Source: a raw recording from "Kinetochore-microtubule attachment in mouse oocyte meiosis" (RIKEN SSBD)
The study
The authors ask how the stability of attachments between kinetochores and spindle microtubules is regulated over space and time in meiosis I, and what part Aurora B and C kinases play.

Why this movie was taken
It is one of a set of raw recordings, probably made to follow Aurora B/C activity on chromosomes with and without inhibition; it was not selected for an event. A live mouse oocyte expresses an H2B-tagged FRET sensor of Aurora B/C activity; H2B targets it to chromosomes. The archive says 500 nM AZD1152, an Aurora kinase inhibitor, was added 1.5 h after nuclear envelope breakdown. The frame of addition is not recorded, and this oocyte may be an untreated control. Left: confocal fluorescence, maximum projection of 5 planes 5 µm apart; green is the donor channel, magenta the acceptor, scaled separately, so hue is not a calibrated ratio. Right: transmitted light, middle plane. Field 30 µm, 0.119 µm per pixel; 47 frames about 5.03 min apart, 0 to 231.3 min. Starting stage is not recorded. Images are smoothed, contrast is fixed, and bleaching is uncorrected. Whole-field jumps are probably re-centring.

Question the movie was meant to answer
Do the sensor's two channels change over time on the chromosomes, and how do chromosome arrangement and shape behave meanwhile?

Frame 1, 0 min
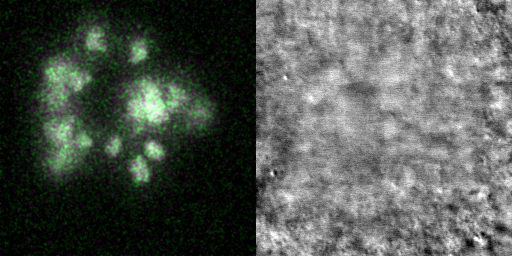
The chromosomes of this oocyte are condensed but not yet aligned, which suggests early prometaphase I, soon after nuclear envelope breakdown. A mouse oocyte carries 20 bivalents, paired homologues held together by crossovers and cohesion. Without centrioles, it builds a spindle from many microtubule-organizing centres, and kinetochores attach to microtubules over several hours, with many early attachments wrong. In other work, Aurora B/C phosphorylates kinetochore proteins to destabilize attachments and permit correction; stable bipolar attachment then normally precedes anaphase and polar body extrusion. The H2B-anchored sensor reports the balance of Aurora B/C and phosphatase activity at chromatin. In the commonly used design, phosphorylation lowers FRET, so inhibition should raise acceptor relative to donor.

Here a few compact bodies 2–3 µm across, probably single bivalents, lie apart from larger clusters, and together they spread over about 20 µm around a chromosome-poor centre. That space may hold the forming microtubule mass, around which chromosomes gather in early prometaphase, but microtubules are unlabelled. Transmitted light shows no clear nuclear envelope or nucleolus, and the finer-textured cytoplasm around the chromosomes fits a zone that excludes large organelles. Both channels mark every chromosome group; this frame is only a baseline and cannot reveal kinase activity or treatment.

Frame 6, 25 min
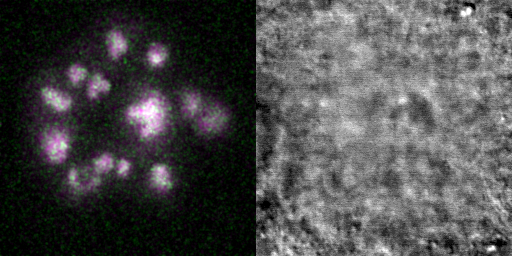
The chromosomes are separating from their clusters while remaining around a chromosome-poor centre, so this still looks like early prometaphase without alignment. The diffuse masses opposite the brightest cluster gradually resolve into discrete bodies, probably single bivalents or small groups, and the space between widens by about 2 µm. Hooked and ring-like outlines appear briefly, as expected for bivalents joined by crossovers. Growing microtubules may be pushing chromosomes outward, as described in other mouse oocytes, while condensation continues; shifts between the widely spaced planes could also sharpen some bodies. The brightest cluster stays intact, and no plate forms.

Across all chromosomes, the sensor's balance moves from donor toward acceptor, by about 1.6-fold. The shift is fastest at the start and then slows, so it was probably already under way when recording began. Donor signal falls by about a quarter while acceptor signal gains nearly a fifth. Donor bleaching alone would not brighten the acceptor, so rising FRET fits better. With the usual design this would mean falling Aurora B/C phosphorylation relative to phosphatase activity, although a maturing acceptor fluorophore could look similar. There is no abrupt step, so the shift identifies no moment of drug addition.

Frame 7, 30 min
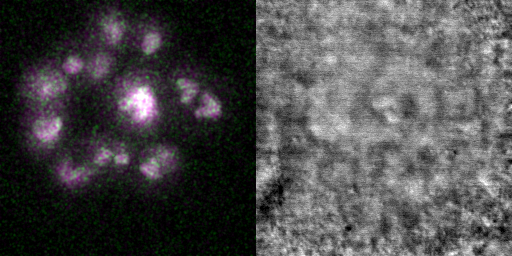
The chromosomes keep their early-prometaphase arrangement around the chromosome-poor centre, with no sign of congression. The whole group shifts together by 1–2 µm, probably through oocyte drift or re-centring, and individual bodies move little relative to each other. The space between the brightest cluster and the chromosomes opposite it stops widening over this interval, so the outward movement is not continuous.

The brightest cluster draws into a more compact mass with a small projection, which may be chromosomes packing closer or turning to overlap in the projection. The pair on its far side now shows as two lobed bodies, as bivalents would, while those on the opposite flank blur. This opposite change suggests the group tilted or moved between the widely spaced planes, so the blurring need not mean decondensation.

The sensor shows no clear step on any chromosome group. The stronger signal in the compact cluster rises in both channels, as denser H2B would produce, and says nothing about kinase activity.

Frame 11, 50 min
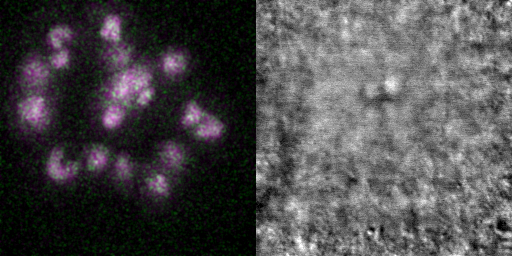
The brightest chromosome cluster, intact until now, is loosening: it elongates by 35 min, grows knobs by 45 min, and by 50 min one body about 2.5 µm long, probably a bivalent, stands nearly clear while a smaller one buds from the flank. It dims in both channels, as expected when overlapping chromatin spreads, though a focus shift may contribute. About 14 bodies outside it, plus several within, would roughly account for 20 bivalents.

The outer chromosomes surround this cluster in projection, so it may lie above or below the presumed microtubule mass. They turn together by roughly 10°, while one pair also reorients locally, merging briefly at 40 min. This suggests spindle or oocyte rotation plus individual pushing or capture by microtubules. A persistent hook fits a chiasma-linked bivalent. No plate forms.

The sensor's balance keeps moving toward acceptor, by about 10% more since 30 min, but it is levelling off. Over this interval donor signal falls while acceptor signal stays flat, so bleaching could contribute to this part of the shift.

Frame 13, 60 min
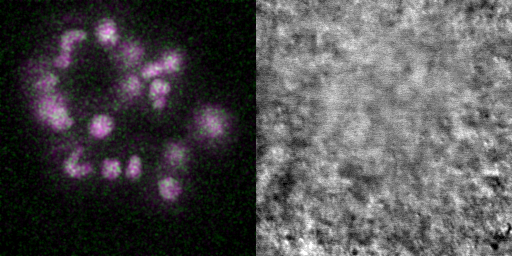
The densest chromosome cluster has now come apart, so this oocyte is dispersing its chromosomes while still in prometaphase I. The body that stood nearly clear at 50 min is free by 55 min and moves away. The remaining chromatin first stretches the opposite way, then resolves by 60 min into several bodies, probably bivalents. One includes the small bud seen earlier, which may be just one lobe of it, and another touches an outer neighbour. About 17–19 bodies can be distinguished, close to the expected 20 allowing for overlap.

The outer chromosomes largely keep their order while shifting and turning slightly together, but the freed body moves about 3 µm against those below it, so oocyte drift alone cannot explain its motion. Microtubules probably push or pull it. In other mouse oocytes, chromosomes spread over a microtubule ball into a belt before biorienting; this dispersal could fit that step, but no belt or plate is established here. The pair that briefly merged at 40 min overlaps again. The sensor's balance shows no clear step.

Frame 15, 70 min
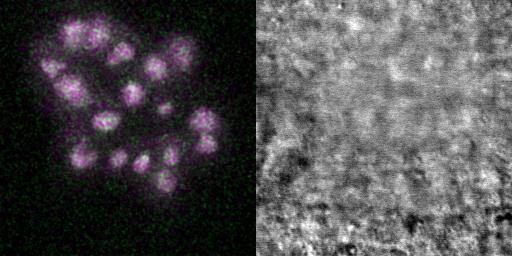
The chromosomes are still redistributing individually in prometaphase I, and no plate or tidy belt has formed. Where the dense cluster broke up, the remaining chromatin stretches into a chain by 65 min and resolves by 70 min into rounded, separate bodies. The chromosomes on the upper-left flank rearrange more than the lower row, which keeps its order and shifts by only about 1 µm. The chromosome-poor space beside them narrows as bodies settle nearer its edge. Such uneven motion fits microtubules acting on chromosomes separately, rather than oocyte drift alone.

The body freed earlier changes from round to oval with little net movement, as a bivalent turning in place would. The blurred outermost body resolves into two, either neighbouring bivalents or the lobes of one. A body near the former cluster dims, leaving a spot just over 1 µm across; it may lie between the imaged planes, so this is no evidence that homologues separated. About 17 bodies are distinguishable, and the sensor balance shows no clear step.

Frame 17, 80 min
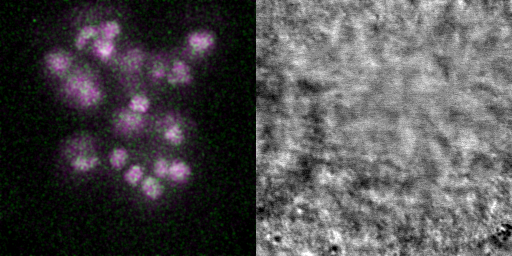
The chromosomes keep changing neighbours in prometaphase I, and their movement is now directional in places. On the right flank, two stacked bodies part: by 75 min the upper one moves about 3 µm inward, while the lower one travels over 4 µm in two steps to join the bottom row by 80 min. The outermost upper-right body instead moves about 2.5 µm outward. Opposite motions cannot come from oocyte drift alone, so microtubule pushing, or motor-driven pulling on individual chromosomes, is likely. Two central bodies also come into contact. The lower half of the group narrows by roughly 3 µm, but no plate forms.

One upper body resolves into two by 75 min, slightly farther apart at 80 min. These may be overlapping bivalents or lobes of one turning, so this is not evidence of homologue separation. The small dim spot from 70 min now lies beside or within a brighter body, consistent with depth changes. Several other bodies blur, probably through defocus. The sensor balance shows no clear step.

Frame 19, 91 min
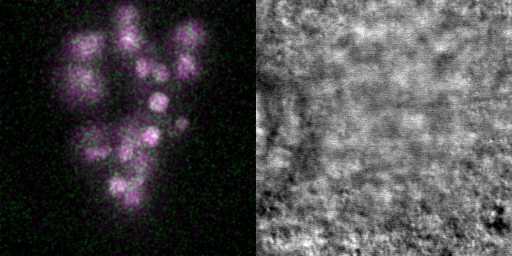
The chromosomes are drawing into a narrower, longer group in prometaphase I, from roughly 20 to 17 µm across, while the upper pair moves outward and the group lengthens by 2–3 µm. The bottom row closes fastest, packing together by 85 min and tapering by 91 min. Its rightmost body has moved inward by about 3–4 µm, and the right inner body touches a central neighbour, then slides downward. On the upper side, two separated bodies come to lie side by side. A chromosome-poor space remains between the left flank and the others. Microtubules probably carry chromosomes along or around the spindle mass, perhaps toward a belt, but rotation could also narrow the projection. No plate is established.

A small body, about 1.5 µm across, stands apart on the right by 85 min and persists. It may be a bivalent seen end-on or partly out of focus; homologue separation is not shown. The left-flank bodies blur, probably through depth changes. The sensor balance shows no clear shared step; 91 min of recording need not mean 1.5 h after nuclear envelope breakdown.

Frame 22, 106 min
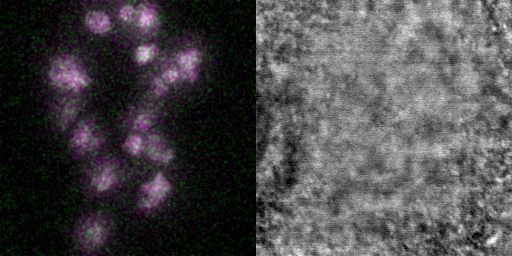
The chromosomes stop converging and spread again in prometaphase I, now lining an elongated, chromosome-poor space. The lower group, which tapered by 91 min, opens into two flanks about 6 µm apart, and its outermost body lies 3–4 µm beyond the previous tip by 101 min. That body may have been carried from the tip or have entered the imaged planes. The two left-flank bodies part from about 4.5 to 7 µm. A central round body instead moves about 2 µm to a neighbour by 96 min, and both then join the right flank as a chain. Such opposite motions suggest microtubules acting on individual chromosomes. The outline could be a belt around a spindle seen obliquely, but the spindle is unlabelled and there is no plate.

The small right-hand body elongates, then shows two lobes about 1.4 µm apart at 101 min before blurring. This supports a bivalent turning from end-on, without showing homologue separation. The sensor balance shows no clear step.

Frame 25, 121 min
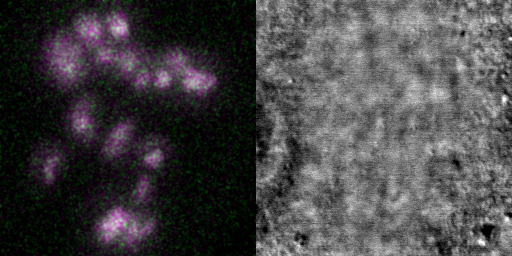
The chromosomes are still exchanging places in prometaphase I, and the outline around the elongated chromosome-poor space has broken up. That weakens the oblique-belt reading at 106 min, since the outline was temporary. Three lower bodies draw together from 111 min into a compact cluster by 121 min. Above, the right-hand chain opens and its neighbours reassemble into an irregular arc about 15 µm across.

On the left flank, a dim body apparently slides about 7 µm past a neighbour that moves some 2 µm the other way. A round body also seems to leave the middle row by 116 min and join the arc, though 5-min sampling leaves its identity uncertain. Such opposing moves suggest individual microtubule transport or pushing; spindle rotation may contribute.

No plate forms. In other work, Aurora inhibition impairs alignment, but prometaphase is naturally long in mouse oocytes, so this does not reveal treatment. The sensor balance shows no clear step.

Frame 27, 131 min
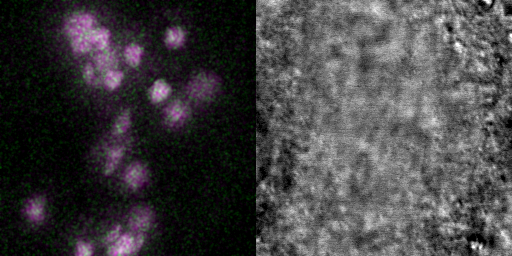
The chromosomes are scattering further along the length of the group in prometaphase I instead of gathering at an equator. The distance between the upper-left cluster and the lower cluster grows from about 22 to at least 25 µm. A left-flank body apparently travels roughly 5 µm to join the upper cluster, and this goes against its neighbours, so microtubules probably transport it separately. The isolated body below descends about 4 µm after 126 min, but the central and lower bodies descend about 3 µm with it, so most of that motion is shared. Elongation of the unlabelled microtubule mass could carry the lower group away from the upper one; tilting or drift may contribute.

The arc at 121 min proves temporary: its right side opens into separate rounded bodies. The lower cluster absorbs a small neighbour by 126 min, then loosens and reaches the field edge, so some chromatin may now be missed. A central oval gives way to a lobed chain, then two bodies nearly 4 µm apart. These may be neighbouring bivalents, and without coordinated separation elsewhere this is not evidence of anaphase.

No plate forms, and the sensor balance shows no clear shared step.

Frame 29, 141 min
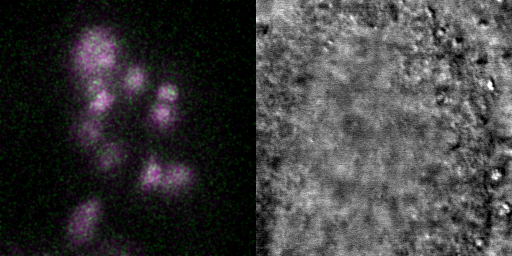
The chromosomes remain mobile in prometaphase I, and the right flank moves toward the lower end against its neighbours. By 136 min the upper-left cluster packs more tightly while an outer right body apparently travels several micrometres downward. By 141 min most upper chromosomes have shifted down together by about 3 µm, probably through drift or re-centring. Beyond that shared shift, the lower right pair moves roughly 3 µm further, and the outermost upper body apparently settles against a round neighbour. Microtubules pushing or carrying individual chromosomes could explain this excess, though rotation may contribute.

The chromosomes again flank a chromosome-poor space, as at 106 min, but that outline proved temporary. The lower cluster largely leaves the field, and the isolated left body is no longer identifiable, so the fall to about a dozen visible bodies does not show chromosomes merging. Blurring of the left chain probably reflects depth. No plate forms, and the sensor balance shows no clear step.

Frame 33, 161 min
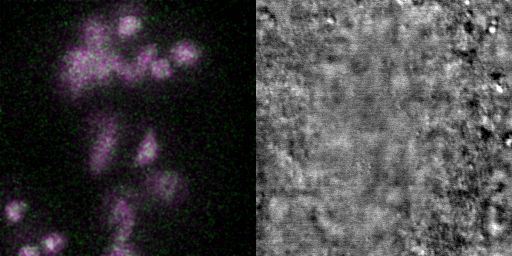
The chromosomes are dividing unevenly into an upper and a lower population in prometaphase I, rather than converging on one equator. On the left flank, one body rises about 2 µm and joins the upper cluster by 151–156 min, while its former neighbour barely moves and then contacts the oval body rising from below. The stacked right pair swings upward several micrometres and turns into line with a third body, leaving a clear gap above the lower group. Microtubules probably carry or push these chromosomes separately, although rotation of the unlabelled spindle could contribute.

By 161 min the upper chromosomes form an irregular band about 16 µm wide, with bodies above it. Because many remain well below, this is neither a complete plate nor coordinated anaphase. Bodies re-entering at the lower edge, helped by a general upward shift, support the earlier view that the count fell because chromosomes left the field. The sensor balance shows no clear shared step.

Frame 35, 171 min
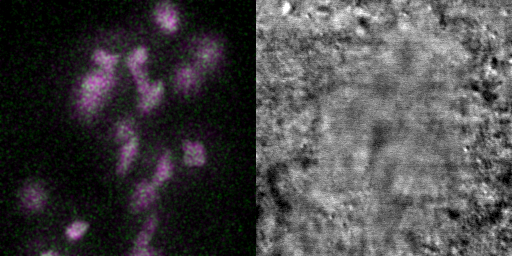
The upper chromosome band opens instead of maturing into a plate, so its line-up at 161 min was temporary and this oocyte remains in prometaphase I. By 166 min the blurred band resolves into a left cluster and a zigzag of separate bodies. By 171 min the central ones form a hooked chain, separated from the left cluster by a narrow gap. The hook may be adjoining bivalents; it does not show homologues parting.

Most of the group first shifts together by about 2 µm, probably through drift or re-centring. After 166 min, however, the lower right body rises roughly 3 µm while its neighbour sinks 1–2 µm to meet a body below, breaking their alignment. Opposite motion so close together suggests microtubules acting on each separately, perhaps through unstable attachments, though rotation may contribute. The uneven upper and lower split persists loosely, without coordinated anaphase. The sensor balance shows no clear step.

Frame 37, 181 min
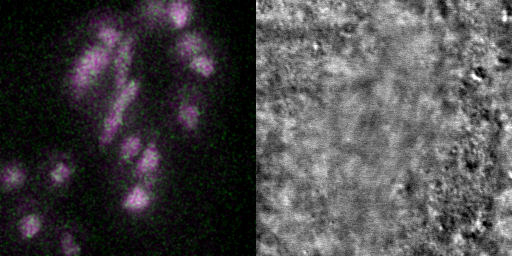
The central chromosomes are lining up along the group's length rather than across an equator, so this oocyte remains in prometaphase I. By 176 min the gap between the hooked chain and the body beneath it has closed, and by 181 min they form a straight rod about 7 µm long, with a dimmer strand above. The elongated upper-left cluster leans nearly the same way, so chromatin may be coming under tension along one spindle axis. The rod could be two bivalents meeting end to end or one stretched bivalent; no homologue separation is shown.

After 176 min most chromosomes shift up together by about 3 µm, probably through drift or re-centring, which also brings lower ones back into view. Beyond that, the bottom central body and one lower-left body rise roughly 2 µm further. The lower pair overlaps and then parts with its tilt reversed, and the upper-right pair also changes tilt. Microtubules probably turn and carry these chromosomes individually, but spindle rotation may contribute. The upper–lower split narrows only slightly, without a plate. The sensor balance shows no clear step.

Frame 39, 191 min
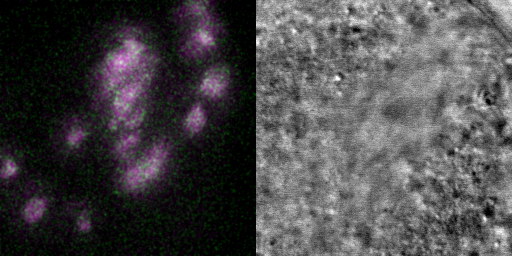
The chromosomes are drawing together along the group's length while packing into a central column, so this oocyte is converging within prometaphase I rather than forming a plate. The straight rod persists at 186 min with a small body beside it, then by 191 min loses its outline and joins the upper-left cluster in a column about 11 µm long. The column's chromatin keeps the rod's oblique tilt, so alignment along that axis outlasts the rod's sharp outline, which overlap may have blurred. Spindle tension along one axis could hold it there. The lower pair also closes into one oval.

Beyond a shared shift, a left-flank body rises roughly 2 µm more than its lower neighbours, toward the column. After 186 min upper and right-flank chromosomes descend 1–2 µm as the lowest rise slightly. This opposing convergence fits microtubule transport, though rotation could foreshorten the group. What is probably the oocyte surface appears near the outer upper chromosomes; spindle migration is possible, but re-centring or drift could explain it. The sensor balance shows no clear step.

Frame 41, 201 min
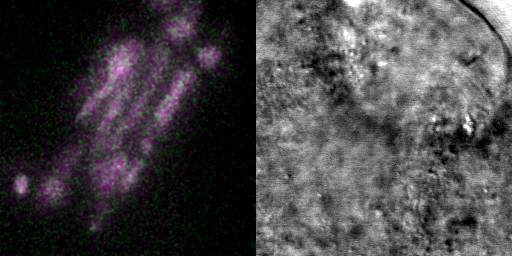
The oocyte has probably entered anaphase I without first forming a plate. By 196 min the central column starts to comb out into oblique streaks, and by 201 min several near-parallel strands, about 7–10 µm long, point toward the nearby oocyte surface. Chromatin aligned this way across several chromosomes suggests spindle force stretching bivalents, or homologues that have not fully parted. The direction is close to that of the earlier rod and column, but far more chromatin now shares it. Cohesin cleavage by separase normally starts this step, but is not visible here.

By 201 min the surface swells into a rounded bulge with a notch and a dark boundary at its base, probably the start of polar body extrusion. In projection, the strands seem to cross that boundary, so chromatin may lag in the cleavage zone; compact bodies remain beyond both ends. Aurora inhibition can override the spindle checkpoint in other mouse oocytes (PMC3937256), but this does not prove treatment. The 191 min convergence may therefore have been a prelude to anaphase. The sensor balance shows no clear step.

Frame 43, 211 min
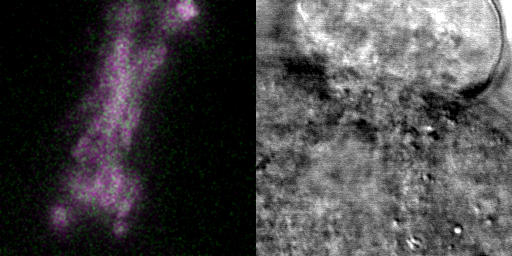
The oocyte is continuing anaphase I and probable polar body extrusion, but its chromatin still spans the cleavage zone. Spindle forces appear to be stretching it: the separate outer strand lengthens from about 7 to 10 µm by 206 min. By 211 min this strand and its neighbours have gathered into one column, narrowing from roughly 9 to 4–5 µm. The bulge rounds up and a dark cleft deepens on each side of its base, leaving a neck through which, in projection, the column passes. The contractile ring, unlabelled here, is probably squeezing spindle and chromatin together, though overlap and rotation could also merge the strands.

On the oocyte side, chromatin broadens into a mass, and the outlying body closes from about 11 to 5–6 µm of it, as poleward gathering would produce. The other end partly leaves the field. Trailing arms or unresolved homologues could explain the bridge; incorrect attachments are plausible, but they do not establish Aurora inhibition. The sensor balance shows no clear step.

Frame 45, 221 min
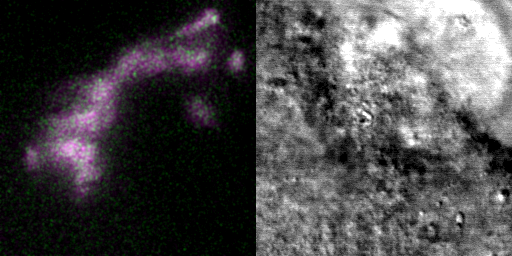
The chromatin still bridges the cleavage zone, so the oocyte has continued anaphase I without resolving into two clear chromosome sets. By 216 min the shared column narrows to about 3 µm at its waist and forks toward the probable polar body. By 221 min it bends, with the polar-body arm swinging further than the oocyte-side mass. The outlying body and short tail beside that mass turn with it, so the oocyte or spindle probably rotated, but unequal turning suggests the bridge also flexes. Closing contractile-ring and spindle forces could squeeze and buckle it.

The cleft on one side lengthens by 216 min; the bulge outline then softens as it shifts, so completion or regression of cytokinesis cannot be judged. The polar-body end, now back in view, shows a strand, a lobe and two separate bodies, consistent with chromosomes parting unevenly, perhaps with trailing arms or unresolved homologues. This does not establish Aurora inhibition, and the sensor balance shows no clear step.

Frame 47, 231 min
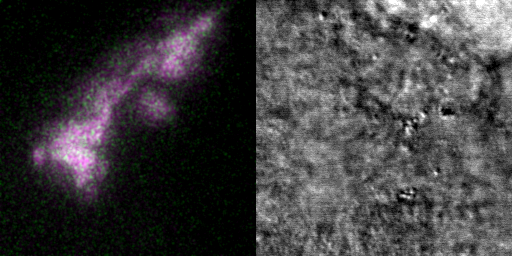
The chromatin is gathering into two masses, yet a bridge still joins them, so by the end of the movie anaphase I remains unresolved in this oocyte. On the polar-body side, the strand, lobe and one separate body draw into a single mass by 226 min, which tapers outward by 231 min. The bridge straightens, undoing the 221 min bend, and thins to about 2–3 µm, while the masses stay roughly 16 µm apart. The other separate body travels nearly 6 µm toward the bridge and the oocyte side, plausibly dragged by spindle microtubules or by rotation.

The bulge flattens by 226 min, and by 231 min its basal cleft is lost and granular cytoplasm occupies its place, though the oocyte-side chromatin barely shifts. Simple drift therefore fits poorly. Furrow regression is plausible: mouse oocytes with kinase-dead Aurora C, or with Aurora inhibitors including AZD1152, begin polar body extrusion and then retract it (PMC3937256). Trapped chromatin could also block cytokinesis, and rotation or defocus could hide the cleft.

Both channels brighten in proportion, as denser chromatin or more of it within the imaged planes would produce. The sensor's balance therefore stays unchanged through the end of this anaphase and does not reveal treatment.

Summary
In meiosis I, spindle microtubules must capture 20 bivalents and attach their homologues to opposite poles. Aurora B/C normally destabilizes wrong attachments, and cohesin cleavage then lets homologues part. In this oocyte, condensed chromosomes began clustered around a chromosome-poor centre, where the unlabelled microtubule mass may lie. The clusters dispersed by about 60–70 min into some 17 visible bodies, probably mostly bivalents. From 70 to about 176 min the chromosomes kept changing neighbours, often moving in opposite directions, which suggests individual microtubule transport or pushing. Belt-like outlines and a band at 161 min were temporary, and no plate was seen. From 181 min central chromatin, first a rod and then a column, took up one oblique direction. Near-parallel strands close to that direction followed at 196–201 min as a bulge grew from the oocyte surface, probably anaphase I and the start of polar body extrusion. Chromatin bridged the cleavage zone and gathered into two masses, but they remained joined at 231 min, after the bulge had flattened.

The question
The sensor's channels do change. On all chromosomes the acceptor-to-donor balance rises about 1.8-fold, fastest at the first frame and level by about 50–60 min, then stays nearly flat, through anaphase too. Donor falls while acceptor first rises, which donor bleaching alone would not produce. With the usual design this means falling Aurora B/C phosphorylation. It could be inhibition that began at or before the first frame, but acceptor maturation could mimic it. Three sister oocytes recorded the same day show only small drifts of roughly 10%. Two of them end with the same stretched, bridged chromatin, so the sensor shift and that ending are not tightly linked, and treatment of this oocyte remains unproven. Chromosome behaviour is clear: dispersal (0–70 min), prolonged disorder (70–176 min), alignment along one axis (181–191 min), then stretched, bridged chromatin (196–231 min). Overlap and field-edge losses limit counting.

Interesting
1. The chromosomes probably entered anaphase without a plate (191–201 min). Two sister oocytes did the same within about 20 min of this time, while a third drew its chromosomes into a compact group with no visible anaphase by 231 min. In other work an Aurora inhibitor overrides the spindle checkpoint in mouse oocytes (PMC3937256). I am moderately confident that no plate formed, since wide plane spacing could hide a tilted one. Imaging securin or cyclin B1 degradation, Mad2 and kinetochores in finer sections would test this.

2. Chromatin bridged the presumed cleavage zone from 201 to 231 min. Unresolved homologues, persistent arm cohesion or wrong attachments could explain it. The bridge is clear in projection; its cause is unknown. Labelling centromeres and microtubules, and testing whether separase activity or artificial Rec8 cleavage resolves it, would help separate these causes.

3. The bulge flattened and its cleft disappeared at 226–231 min, while oocyte-side chromatin barely shifted. Polar body extrusion may have failed: Aurora inhibitors including AZD1152 cause extrusion followed by retraction in mouse oocytes (PMC3937256), and in one sister oocyte the two bridged masses drew back together. My confidence is low to moderate, because rotation or defocus could hide the furrow. Whole-oocyte imaging of membrane and myosin II, in matched treated and untreated oocytes, would test this.

